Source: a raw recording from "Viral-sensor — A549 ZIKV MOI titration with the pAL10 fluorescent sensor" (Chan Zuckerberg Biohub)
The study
Live A549 human lung adenocarcinoma cells carrying a fluorescent (GFP) Zika-virus sensor were imaged over time on a Dragonfly confocal. There is one uninfected well (03) and Zika wells at MOI 5 (04), 1 (05) and 0.2 (06), 16 fields each.

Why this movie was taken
It is one field of the MOI 1 well in this titration, part of a viral-sensor timelapse collection; it was not chosen for what it shows. Left: sensor fluorescence (white). Right: label-free phase of the same field, one plane. From general knowledge, not the record, such sensors are anchored in the endoplasmic reticulum and move into the nucleus once the viral protease cuts them. 100 frames, 30 min apart, 0 to 49.5 h after the first frame; time since infection is not recorded. 0.412 µm per pixel. Fluorescence is a projection that may miss part of the cells' depth, reduced in size, gamma 0.7, fixed contrast; the brightest parts can saturate. No bleaching, drift or focus correction. Fields of one well may overlap. There is no separate nuclear or cell-death marker.

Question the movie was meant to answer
Do the sensor's brightness and location within cells change over time at MOI 1, in which cells and when, and does cell appearance in phase change too?

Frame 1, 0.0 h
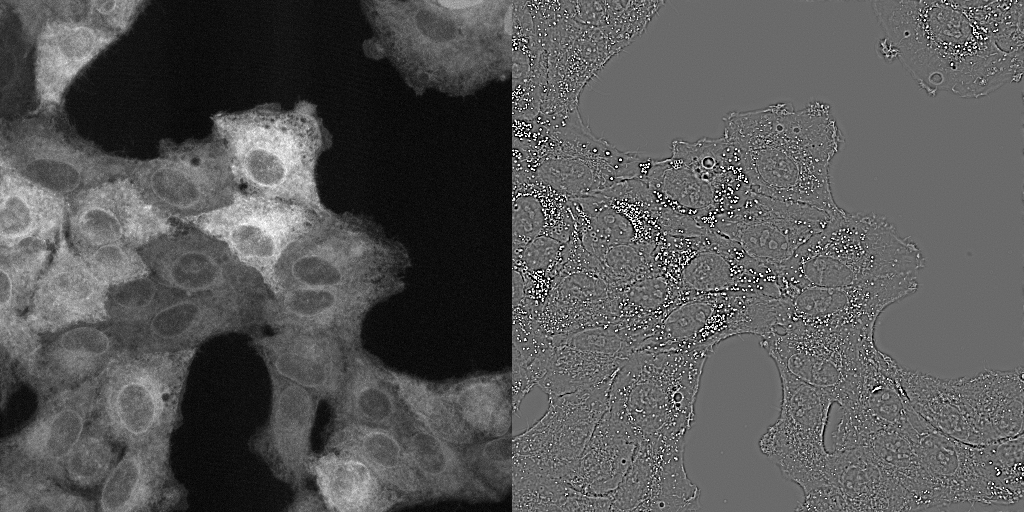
These A549 lung epithelial cells carry a GFP sensor that, in designs of this kind, is tethered to the endoplasmic reticulum (ER). Zika virus replicates on that same membrane, where its NS2B-NS3 protease cuts the viral polyprotein. If the protease also cuts the tether, the freed GFP fragment should enter the nucleus, as a related flavivirus reporter does (PMC9640912), so a nucleus that becomes brighter than its cytoplasm would report active viral protease in that cell. At MOI 1, randomly distributed infectious particles would leave roughly a third of cells uninfected at first, so responses should be staggered, with later ones possibly reflecting spread.

Now nearly all cells look uncleaved: the sensor fills a reticular cytoplasm and outlines the nuclear envelope, which is continuous with the ER, while the nuclei stay darker. The faint signal inside them could be a little free GFP or light from ER above and below. The exceptions are two bright ovals cut off by the field edges at the upper right, which resemble sensor-filled nuclei; the cell lying between them has its own dark, rimmed nucleus. Brightness differs severalfold between neighbours, probably reflecting expression level, so location is a better readout than intensity. Small dark gaps in the sensor are probably vesicles or lipid droplets excluding ER. In phase, the cells are flat, attached and spread in an open sheet with ruffled free edges, and show no obvious virus-induced damage.

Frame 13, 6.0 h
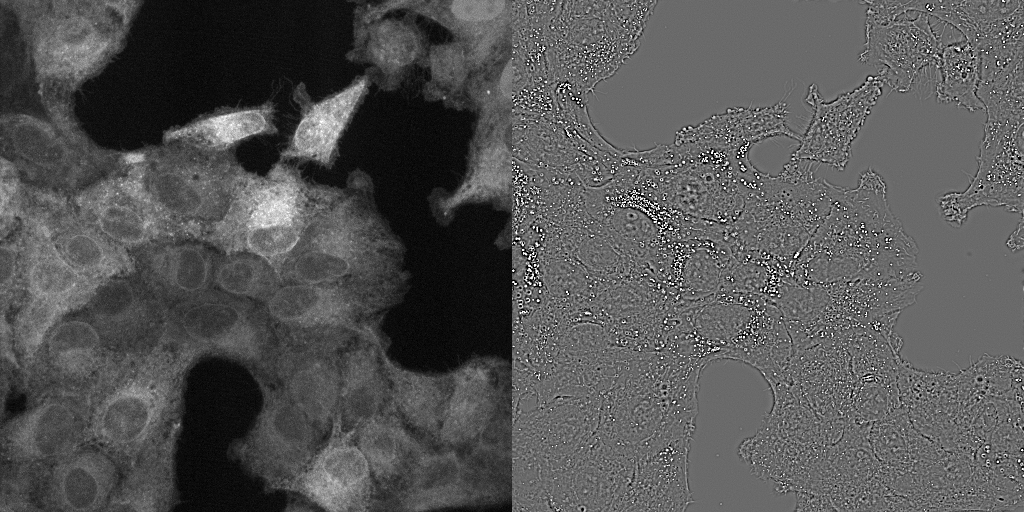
The sheet is still behaving as a growing, migrating epithelial population, with no clear wave of protease activity. The bright cell at the free edge divides: it stays spread until 4 h, is rounded by 5 h while held by fine retraction fibres, and by 6 h two similarly bright, compact cells lie in its place. At 5 h its sensor surrounds a dark centre, as expected if the nuclear envelope has broken down and condensed chromosomes exclude ER membrane. The daughters are re-spreading with nuclear outlines restored, so this rounding was mitosis, not virus-induced death. Their brightness probably reflects inherited sensor packed into smaller, thicker cells.

The dark-nucleus cell at the upper right divides too, rounding on a fan of retraction fibres at 5.5 h and leaving two cells at 6 h, while another cell migrates in from the side and narrows the gap. Edge cells elsewhere extend and retract protrusions. Most nuclei remain darker than their cytoplasm, so cleavage is undetected there. The two bright ovals at the upper right edges persist as the only candidates. Modest dimming in other cells could be bleaching, spreading or focus rather than sensor loss.

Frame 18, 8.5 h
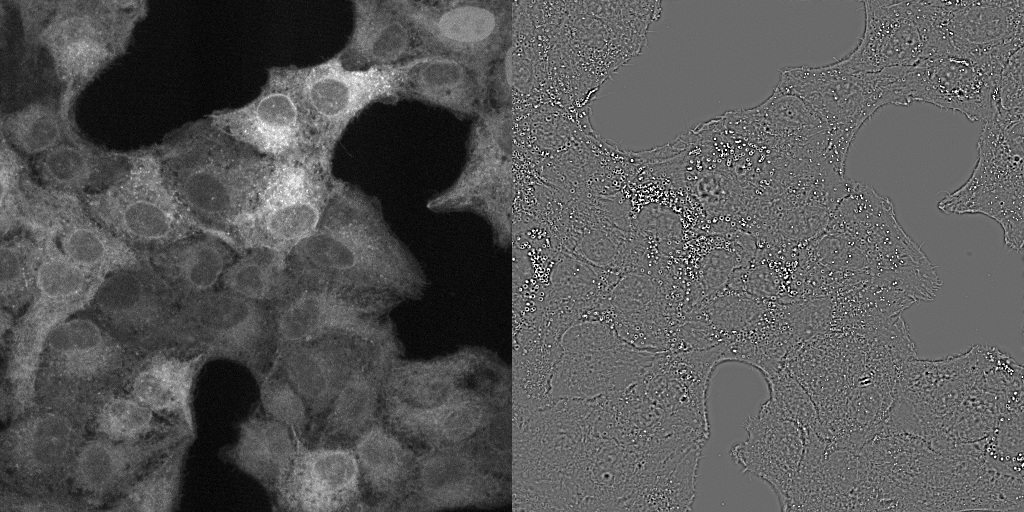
The sheet is still proliferating and closing its gaps. The earlier daughters touch again by 6.5 h and round out their nuclei, and by 8.0 h they have joined the cells below and stretched toward those across the gap, probably by actin-driven spreading and new adhesions. Their bright nuclear rims and darker nuclei argue that their sensor is still mainly tethered.

At least two more divisions follow: a cell at the upper left rounds at 7.0 h, and one beside the lower gap rounds at 7.5 h on retraction fibres. Each is replaced by two smaller cells. A third cell rounds near the lower gap at 6.5 h and probably also divides. Rounding followed by re-spreading fits mitosis rather than virus-induced death.

The bright oval at the upper right edge is now in full view: a nucleus clearly brighter than its cytoplasm, in a flat cell. This strengthens it as a cleavage candidate, but its brightness since the start also allows protease-independent free GFP. No other nucleus has clearly switched.

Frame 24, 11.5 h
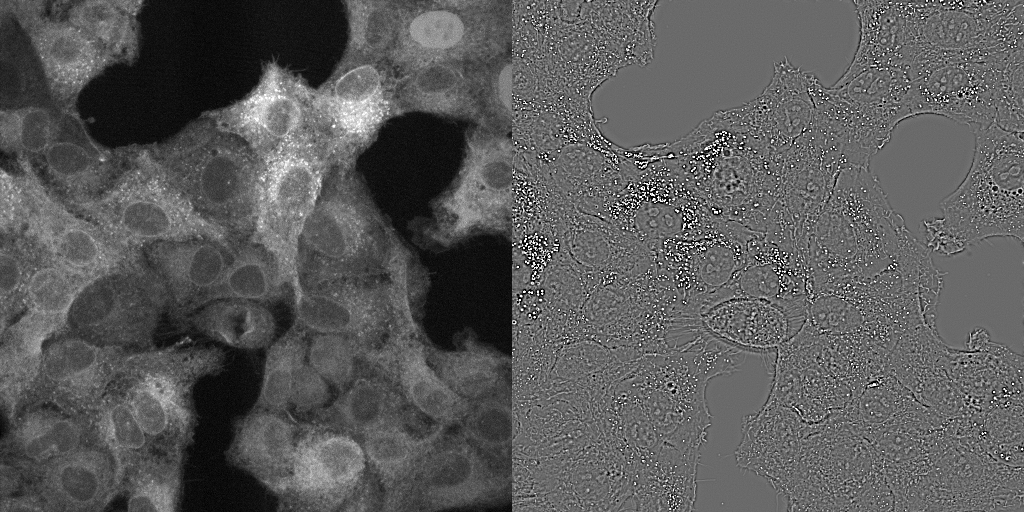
The population is still cycling and rearranging, with no general switch of sensor into nuclei. Above the lower gap, a cell has just rounded by 11.5 h, held by a fan of retraction fibres. Its sensor lies around a narrow dark bar, probably a metaphase plate seen edge-on that excludes ER. Another cell to the right of that gap rounds at 9.5 h and leaves two compact cells by 10.0 h, and slit-like dark centres suggest mitoses at the lower left and top left. These cells still commit to division, so nothing yet indicates widespread cell-cycle arrest or death.

An elongated cell slides along the right free edge, while the cell facing it ruffles. The gaps are being reshaped more than steadily closed, which tempers my earlier reading.

The bright nucleus persists at a steady level, roughly 1.7 times its surroundings and in a cell that keeps its ER signal, unlike a sensor being progressively cleaved. The second bright nucleus, glimpsed at the right edge since the start, moves further into view; neither one switched while visible. The brightest cells show more scattered cytoplasmic puncta, perhaps sensor in ER clusters or lysosomes, which is not evidence of cleavage.

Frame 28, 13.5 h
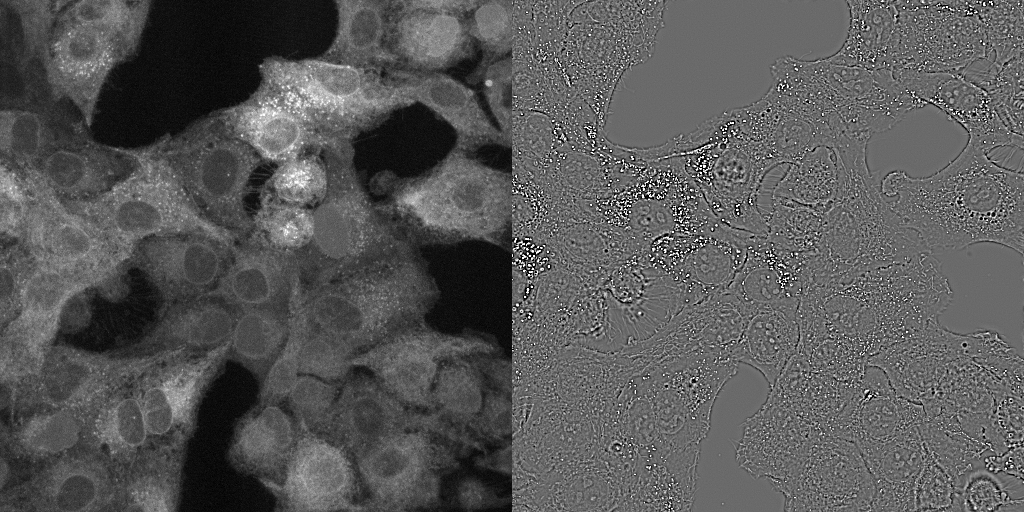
The sensor now switches location in view for the first time, in two cells. In the cell just right of the bright dividing one, the nucleus at 11.5 h is rimmed and no brighter than the surrounding ER; by 12.5 h the nucleus is evenly filled and the rim is fading, and by 13.5 h it clearly outshines the cytoplasm. No mitosis precedes this one, so entry of freed GFP through intact nuclear pores is likely, making it the best candidate yet for ER-tether cleavage by NS2B-NS3. At the lower left, a daughter of the 9.5 h division fills its nucleus over the same hours, so the switch also occurs soon after mitosis. Both cells stay flat and attached, so any cleavage precedes visible damage.

The brighter neighbour rounds by 13.0 h, with sensor around a dark chromosome region, and is two cells by 13.5 h. The earlier metaphase cell has already divided, and its daughters have rimmed nuclei at 12.5 h. The original bright-nucleus cell also rounds at 13.0 h, on retraction fibres around a dark centre; two bright nuclei there at 13.5 h are probably its daughters, suggesting that free GFP has re-entered the nuclei and that this cell could still divide.

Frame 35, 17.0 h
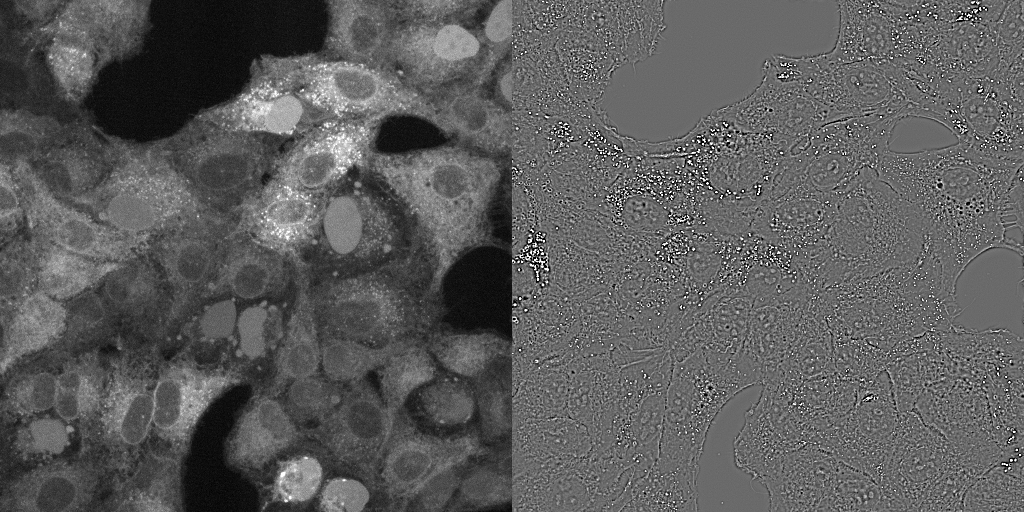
Sensor release is now spreading through the field, cell by cell and in some cases sister by sister, consistent with staggered infections reaching effective NS2B-NS3 activity. The first clear switcher keeps accumulating nuclear GFP while its outer cytoplasm dims, as expected if tethered sensor is being depleted. The brighter cell at the free edge still has a rimmed nucleus at 15.0 h but a filled one by 16.0 h, so its switch is faster. The two neighbouring central nuclei that fill between about 13.5 and 15 h are the products of the 11.5 h metaphase, so these sisters switch together a few hours after division, probably sharing an inherited infection. A lower-right nucleus fills from about 14.5 h and one at the left is evenly filled by 17.0 h, neither with a preceding mitosis in this interval.

Several switched cells gain smooth, round cytoplasmic bodies. These could be pools of freed GFP, remodelled ER or nuclear fragments; the sensor alone cannot tell. One central nucleus becomes lobed, possibly indented by a replication compartment, which in Zika infection assembles beside the nucleus (PMC13517270).

A cell near the bottom rounds at 14.5 h and divides by 15.0 h; both daughters soon have bright nuclei. The bright central daughters re-spread with intact rims, so mitosis alone does not cause the switch. Phase shows no widespread rounding or detachment, and a lower-left gap closes.

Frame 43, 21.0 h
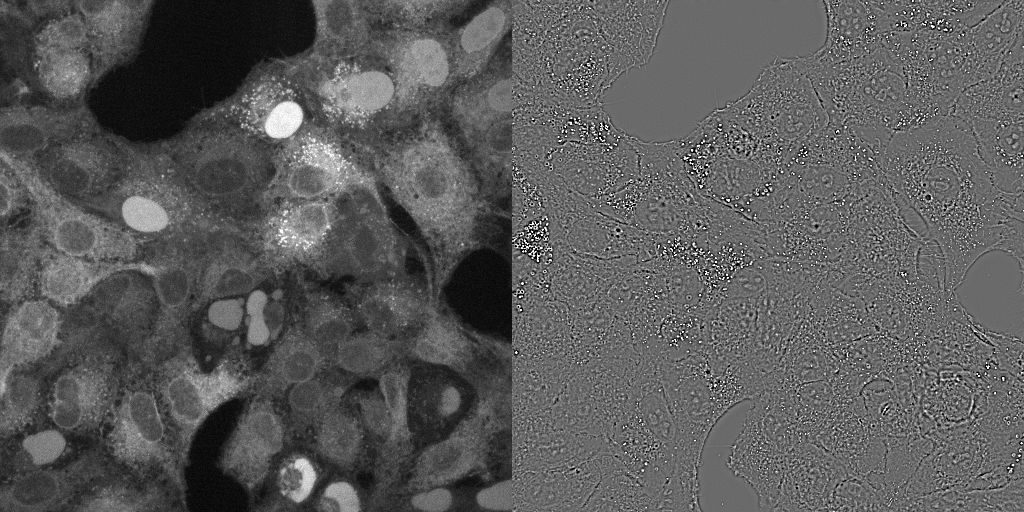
Sensor release now runs to depletion in the earlier switchers while new cells join. The free-edge cell's nucleus brightens steadily as its reticular ER signal fades, leaving mainly puncta, consistent with sustained NS2B-NS3 cleavage and nuclear import. The left switcher follows, its nuclear signal roughly doubling, and the bright neighbour beside the free-edge cell fills its rimmed nucleus between about 18.5 and 21.0 h. Two adjacent cells at the lower-right corner, probably sisters, fill their nuclei almost together between about 18 and 20.5 h. The two bright central daughters still keep their rims.

The first clear switcher's nucleus develops a cleft by 20.5 h. By 21.0 h its GFP has spread through the cell around a darker centre. This is redistribution of a soluble fragment rather than its loss, probably nuclear envelope breakdown at mitotic entry; envelope rupture is the alternative. Just below, an unswitched cell contracts around a dark centre at 19.0 h and apparently divides.

Switched nuclei deform further: the central one pinches into lobes, and one at the bottom curls around a dark hollow, perhaps a replication compartment. At the lower right, the switched cell's nucleus shrinks within sensor-depleted cytoplasm, and the cell gains a thick, rounded phase outline by about 20 h, possibly early cytopathic change.

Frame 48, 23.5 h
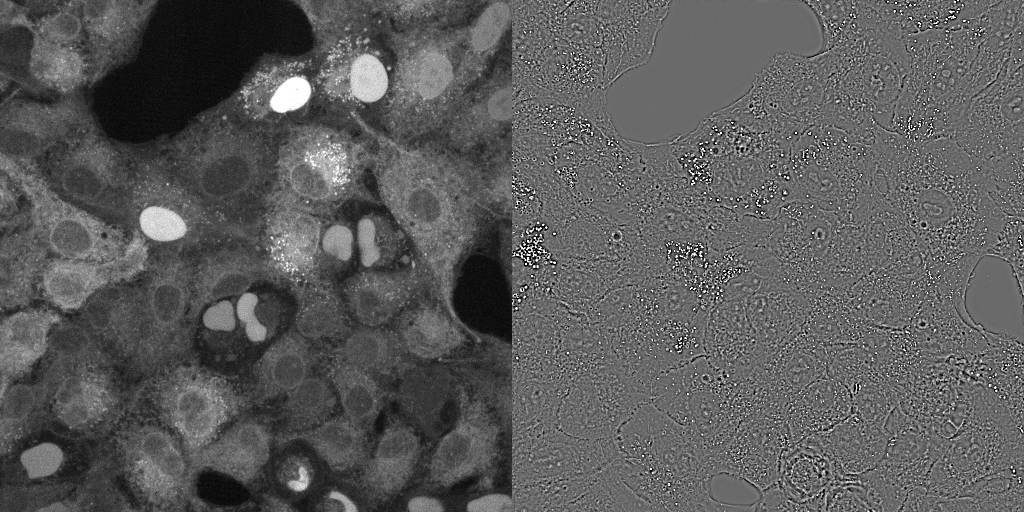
The first clear switcher completes mitosis, which favours nuclear envelope breakdown over the rupture I offered earlier. Its GFP is still spread through a compact cell at 21.5 h and lies in two diffuse daughter regions by 22.0 h. By 22.5 h it fills two nuclei amid darkened cytoplasm, a fast return that fits import of a soluble fragment once the envelopes reseal. The daughters still lie close together, so complete cytokinesis is uncertain, and one nucleus becomes constricted. Sensor release therefore does not by itself stop division.

The free-edge cell's neighbour keeps concentrating GFP in its nucleus while its ER signal fades to puncta, but the bright central daughters remain rimmed.

The suspected cytopathic cell at the lower right now probably dies. Its nuclear GFP dims sharply from 22.5 to 23.5 h as its thick phase outline collapses, suggesting membrane failure and leakage. The bottom cell's curled nucleus narrows to a crescent while its phase outline thickens, but its GFP stays bright, so the nuclear envelope still holds and the cell need not be dying.

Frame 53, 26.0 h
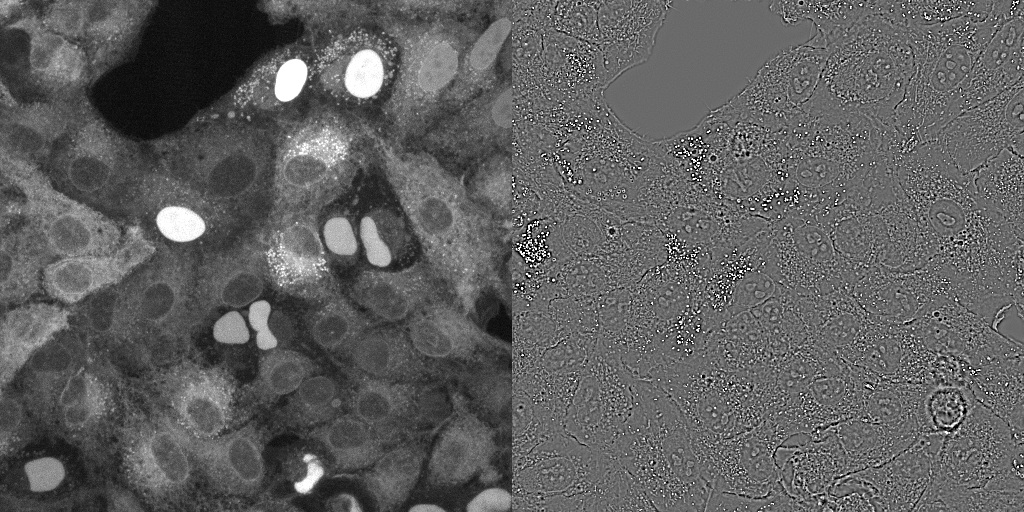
No new cell clearly switches in this interval. Instead, released GFP keeps building up in cells that have already switched, while their neighbours keep migrating. The left switcher and the free-edge cell's neighbour gain nuclear signal, and the latter's cytoplasm now holds mostly puncta, consistent with continued cleavage and import. The two bright central daughters keep their rimmed, darker nuclei as their puncta persist, so puncta still do not predict release.

The first switcher's two nuclei remain side by side in sensor-poor cytoplasm. One bends around a dim round body, which could be a replication compartment, and a binucleate cell remains possible.

At the lower right, the dying cell swells into a rounded, vesiculated phase body by 24.0 h and shrinks to a compact remnant by 26.0 h, with no strong GFP, supporting membrane failure. The bottom cell has not followed: it retains bright GFP in an increasingly irregular nucleus while its thick outline loosens. Unswitched cells close the bottom gap and nearly close the right one.

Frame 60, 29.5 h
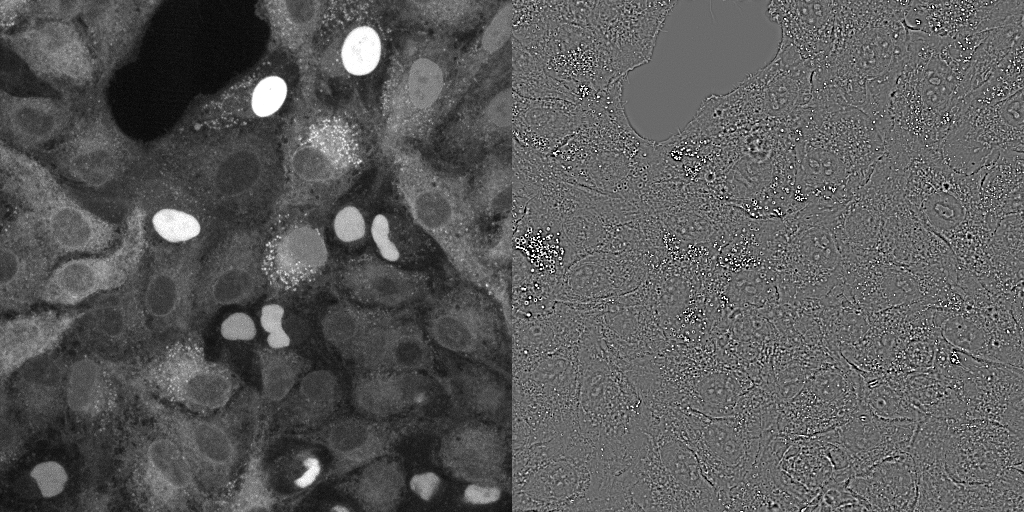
Sensor release resumes, now in the lower of the two bright central daughters. Its nucleus is still rimmed at 27.0 h, brightens by 28.0 h and is evenly filled by 29.0 h as the rim and reticular ER signal fade. It does so without rounding, which fits NS2B-NS3 cutting the tether and GFP entering through intact pores. The upper daughter keeps its rim and darker nucleus despite similar puncta, so the sisters have diverged about 16 h after division. They may have inherited unequal viral loads, or the lower one may have been infected later, perhaps by spread; timing alone cannot separate these. A lower-left cell begins the same change, its nucleus losing its contrast with the cytoplasm by 28.5 h and just exceeding it at 29.5 h.

In the first switcher, one nucleus becomes thinner beside the dim round body, consistent with continuing deformation. The dead cell's remnant swells and loses phase contrast by 27.0 h, then flattens from view as the sheet becomes nearly continuous there. From 28.5 h a small, strongly GFP-positive body lies at that site, probably sensor condensed in an apoptotic remnant beneath or engulfed by neighbours. The bottom cell still holds GFP in its crescent nucleus, so deformation can persist for hours without envelope leakage.

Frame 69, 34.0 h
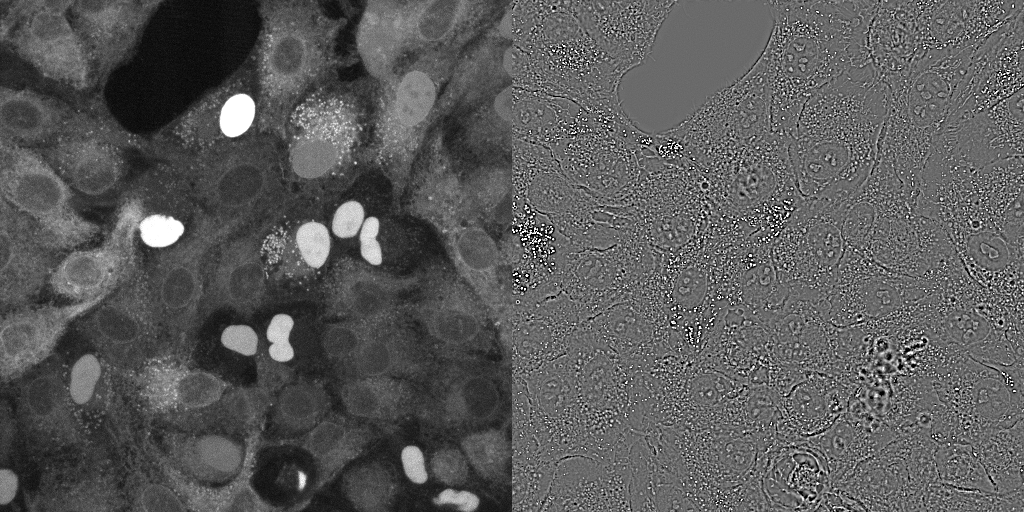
Sensor release is now spreading to cells held back until this interval, including the upper bright central daughter. Its nucleus keeps a rim through 32.0 h, fills from about 32.5 h and is even and rimless by 34.0 h, without rounding. It follows its sister by only about 4 to 5 h, so the divergence was a delay: shared infection with unequal viral load, or separate infections, would both fit. The sister keeps importing GFP as its remaining cytoplasmic signal condenses into puncta. The lower-left cell also fills progressively, reaching more than twice its surroundings by 33 h, and a bottom cell fills more weakly by 33 to 34 h.

At the top edge, the free-edge cell's neighbour, whose nucleus is intact and intensely bright at 33.0 h, spreads its GFP through the cell by 33.5 h and rounds up by 34.0 h, as expected for nuclear envelope breakdown at mitotic entry.

The cell with the crescent nucleus rounds further, its phase outline becoming vesiculated; its GFP profile thins to a sliver at 34.0 h, from GFP loss or from a change in orientation or focus.

At the lower right, the GFP-bright remnant and a signal-free round body beside it stand out as two rounded phase bodies at 32.0 h. By 32.5 h the GFP is gone and a vesicular cluster lies there, more likely the final breakup of the earlier dead cell's remains than a new death. A rounded pair nearby at 32.0 h suggests continuing division.

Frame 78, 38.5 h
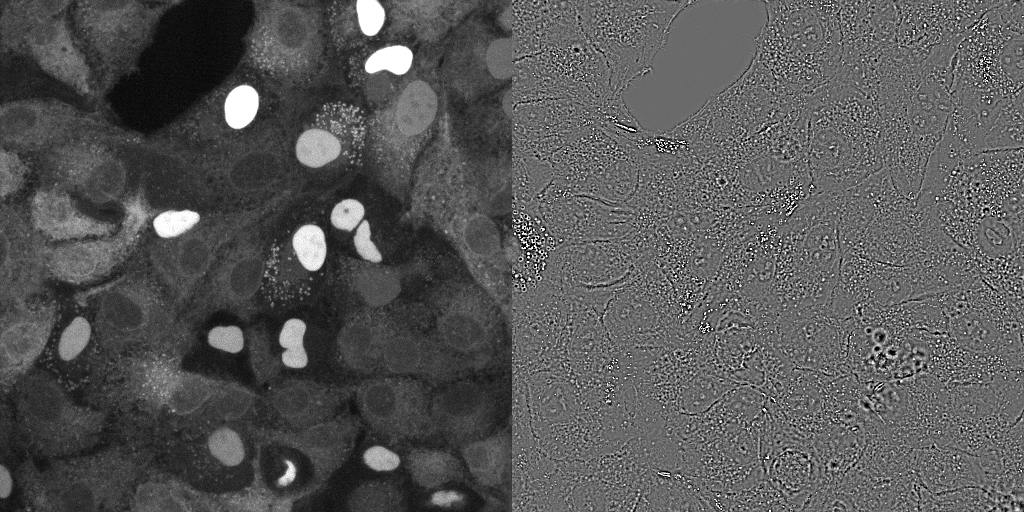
Released GFP keeps accumulating in switched cells, and infection still does not stop division. At the top right, the free-edge cell's former neighbour, diffuse and rounded at 34.0 h, forms two GFP-containing nuclei by 34.5 h that are intensely bright by 35.0 h. They are the daughters of a strongly switched cell re-importing freed sensor after mitosis, as the first switcher did. One nucleus then bends around a dim round body. At the left, an unswitched cell rounds around a dark centre at 35.0 h and leaves two compact daughters by 35.5 h.

The upper central daughter's nucleus brightens steadily while its reticular ER signal fades, repeating its sister's course. The weakly switched bottom cell also strengthens. Beside that sister, a smooth, rimless nucleus appears by 37.5 h, barely brighter than its surroundings, possibly another, weaker release.

The crescent-shaped nucleus regains a full profile from 34.5 h, so its thin appearance at 34.0 h came from orientation or focus rather than GFP loss. The lower-right vesicular cluster disperses without neighbouring cells collapsing, consistent with remains lying on the sheet.

